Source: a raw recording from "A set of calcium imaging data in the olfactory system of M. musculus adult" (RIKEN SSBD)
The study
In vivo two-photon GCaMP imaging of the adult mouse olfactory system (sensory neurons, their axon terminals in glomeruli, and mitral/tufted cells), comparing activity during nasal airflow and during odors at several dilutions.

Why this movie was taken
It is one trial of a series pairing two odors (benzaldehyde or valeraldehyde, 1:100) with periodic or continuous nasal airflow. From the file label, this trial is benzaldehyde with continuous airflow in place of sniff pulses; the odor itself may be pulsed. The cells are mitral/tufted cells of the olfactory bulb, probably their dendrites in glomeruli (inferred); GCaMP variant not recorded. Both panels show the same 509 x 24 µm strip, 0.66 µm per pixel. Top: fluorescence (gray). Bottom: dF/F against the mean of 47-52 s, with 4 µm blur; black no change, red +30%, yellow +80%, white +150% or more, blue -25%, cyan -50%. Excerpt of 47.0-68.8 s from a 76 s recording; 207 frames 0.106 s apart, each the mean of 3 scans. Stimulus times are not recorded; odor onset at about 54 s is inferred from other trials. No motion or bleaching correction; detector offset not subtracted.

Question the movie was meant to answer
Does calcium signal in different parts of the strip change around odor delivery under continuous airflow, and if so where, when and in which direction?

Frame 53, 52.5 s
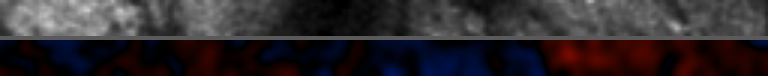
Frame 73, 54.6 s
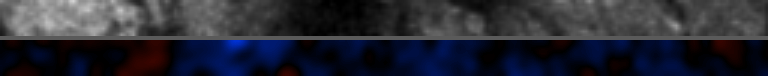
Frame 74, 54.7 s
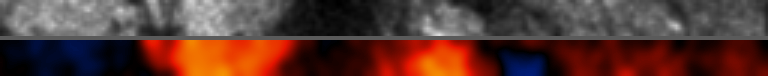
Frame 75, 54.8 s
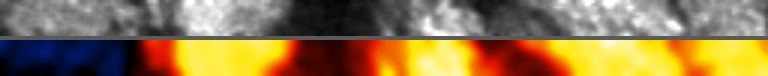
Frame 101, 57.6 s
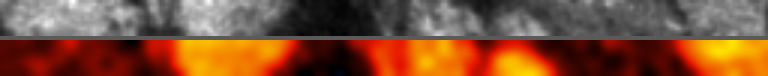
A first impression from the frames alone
One glomerulus answers the first pulse strongly and almost ignores the other nine. Seen: this neuropil rises to about 136% with the first burst, alongside the far-end glomerulus, then is at its mean by 55.7-55.8 s and later carries only a weak rhythm. The far-end glomerulus, across a narrow diagonal seam, keeps pulsing to the end. Common odor delivery is therefore not the cause. Known: strong odor can cause rapid adaptation or depolarization block in sensory neurons, and interneurons can gate tufted-cell input. Inference: the patch acts as an onset detector, through presynaptic inhibition, receptor adaptation or block, or recruited periglomerular inhibition. The switch within roughly one cycle is unusually complete compared with the graded adaptation elsewhere.

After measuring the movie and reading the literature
One smell glomerulus mainly answers the first pulse
In one mouse's smell centre, one patch of nerve endings lit up strongly to the first of ten odor pulses and far less to the rest while its neighbours stayed active, in all six recordings examined, but nearly completely only in two benzaldehyde recordings; the cause was not tested and may be a strong case of already known rapid adaptation.

The tests that would name the cause could not be run: no movie here changes the dose, images sensory terminals or blocks inhibition. What follows is a firm observation and an untested mechanism.

The broad patch beside the far-end glomerulus acts as one bounded unit. Its calcium signal rises to 138% at the first odor pulse and is below three baseline SDs about half a second later. None of the nine later peaks reaches half of the first; three neighbours manage nine of nine, the far-end glomerulus only three. A weak 0.6 s rhythm survives. All 35 sub-blocks switch, structure stays in place, and shifts are below half a native pixel. Both readouts agree, and the same frame averaging shows pulses next door, so projection, averaging or excerpting did not produce it.

By peak height the patch is the most attenuated place in the strip in 6 of 6 movies. Near-complete loss occurs in 2 of 6, both benzaldehyde with continuous airflow (6-8% of the first peak). Elsewhere it is partial: 21% for benzaldehyde periodic, 26-27% for valeraldehyde continuous, 43% for valeraldehyde periodic. One measure goes against the contrast. Measured from the preceding trough, later rises shrink everywhere, because neighbours ride on a plateau; the patch is then lowest in 5 of 6, narrowly in one. This is one glomerulus, presumably one animal, one dose.

Neighbours answering every pulse show that odor kept arriving. In both benzaldehyde continuous movies the patch decays about as fast as the far-end glomerulus does when the odor response ends, so its drive largely stops. My preferred inference, about 50%, is rapid adaptation of that receptor type's sensory input. Bulbar inhibition, about 38%, is nearly as good. Against the first: the patch starts after two neighbours in 6 of 6; after valeraldehyde it ends above baseline; and the airflow rhythm after benzaldehyde fell more in a glomerulus without the effect. Against the second: a still later glomerulus is not silenced, and the far-end neighbour, driven harder by valeraldehyde, coincides with weaker suppression. Why airflow mode matters is unexplained.

The source paper was not found; its Figure 8/S8 may plot these traces. The nearest paper opened, PMC8059884, already reports glomeruli that become 'highly adapting' at high concentration beside steady ones, with calcium following glutamate. What is left is one clean, fast example, graded by odor and airflow. Imaging sensory terminals in this glomerulus across dilutions would decide where the switch sits.

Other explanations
1. Inhibition within the bulb (periglomerular, short-axon or presynaptic GABA-B) after pulse 1: about 38%, untested. For: the patch starts after G2 and G3 in 6 of 6; suppression of later-activated channels (PMC12236928) and output adapting more than input (PMC8474650) are published. Against: the small glomerulus starts later still in 6 of 6 and is not silenced, so lateness alone does not predict it; FAR is driven harder by valeraldehyde (565-602 v 350-380 gray-%, continuous trials) yet the patch is then less suppressed, so inhibition scaled to FAR alone is not it; PMC8059884 finds little evidence for lateral inhibition suppressing mitral/tufted calcium.
2. Depolarization block of mitral/tufted dendrites: about 5%. Calcium would be expected to stay raised (inference) but falls to baseline. Block in sensory neurons is a variant of the main explanation; in PMC7198493 burst-then-silence appears in OMP knockouts while controls keep firing.
3. First pulse physically stronger, above a steep threshold of this glomerulus: about 6%. In the continuous Bz trials G2, G3 and small have pulse 2/pulse 1 of 0.88-1.04, so any excess is modest; no odor or flow trace exists to exclude it.
4. Focus, motion, bleaching, averaging or display artefact: about 1%.

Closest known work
Nearest: PMC8059884 (opened). Glutamate onto mouse mitral/tufted dendrites over repeated 2 Hz inhalations; some glomeruli turn 'highly adapting' at high concentration while others in the same field do not, and calcium follows glutamate. Left as new: only this example, a near-complete drop within about one cycle in one glomerulus, graded by odor and airflow mode. I read passages, not its figures, so an equally fast case may be plotted there.
PMC8474650 (opened): output adapts more than sensory input across repeated presentations; slower, bulbar site.
PMC4585128 (opened): habituation after 30 s odor attributed to the periphery; cites Lecoq 2009 for fast peripheral adaptation.
PMC12236928 (opened): early glomeruli suppress later-activated mitral/tufted cells within a sniff, including with benzaldehyde; not pulse-to-pulse.
PMC7198493 (opened): sensory neurons silenced by repeated stimuli in OMP knockouts.
PMC3578271 (abstract only): juxtaglomerular cells coding odor onset.

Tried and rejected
Focus loss or drift: rejected. Clipping: both readouts give the same patch ratios within 0.01-0.02 in 6 of 6 movies; clipping only understates pulse 1. Averaging: each frame is the mean of 3 scans (0.106 s); the decay lasts about 0.4 s, and the same averaging shows pulses in neighbours, so later bursts of similar size would not be hidden. The 4 µm blur and 47-52 s baseline affect the colour panel only; gray agrees. The excerpt stops at 68.8 s, so recovery is not testable. No raw data were available.
A few bright dendrites only: rejected. ROI choice: rejected by the whole-strip scan; blocks at both edges are intermediate, as expected from mixing. Light spilling from FAR: late rise is flat across the patch in Val continuous (about 4-5 units at x 575-650, dark gap 0.4-0.8, FAR 54); in Bz continuous a small contribution to the rhythm is not excluded.
Corrected from my first draft: the onset lags, the time to baseline, and the omission of the rise-from-trough measure. The 0.5 structure correlation in movies 21-22 probably came from FAR pixels in that ROI; the inner ROI gives 0.93-0.95.

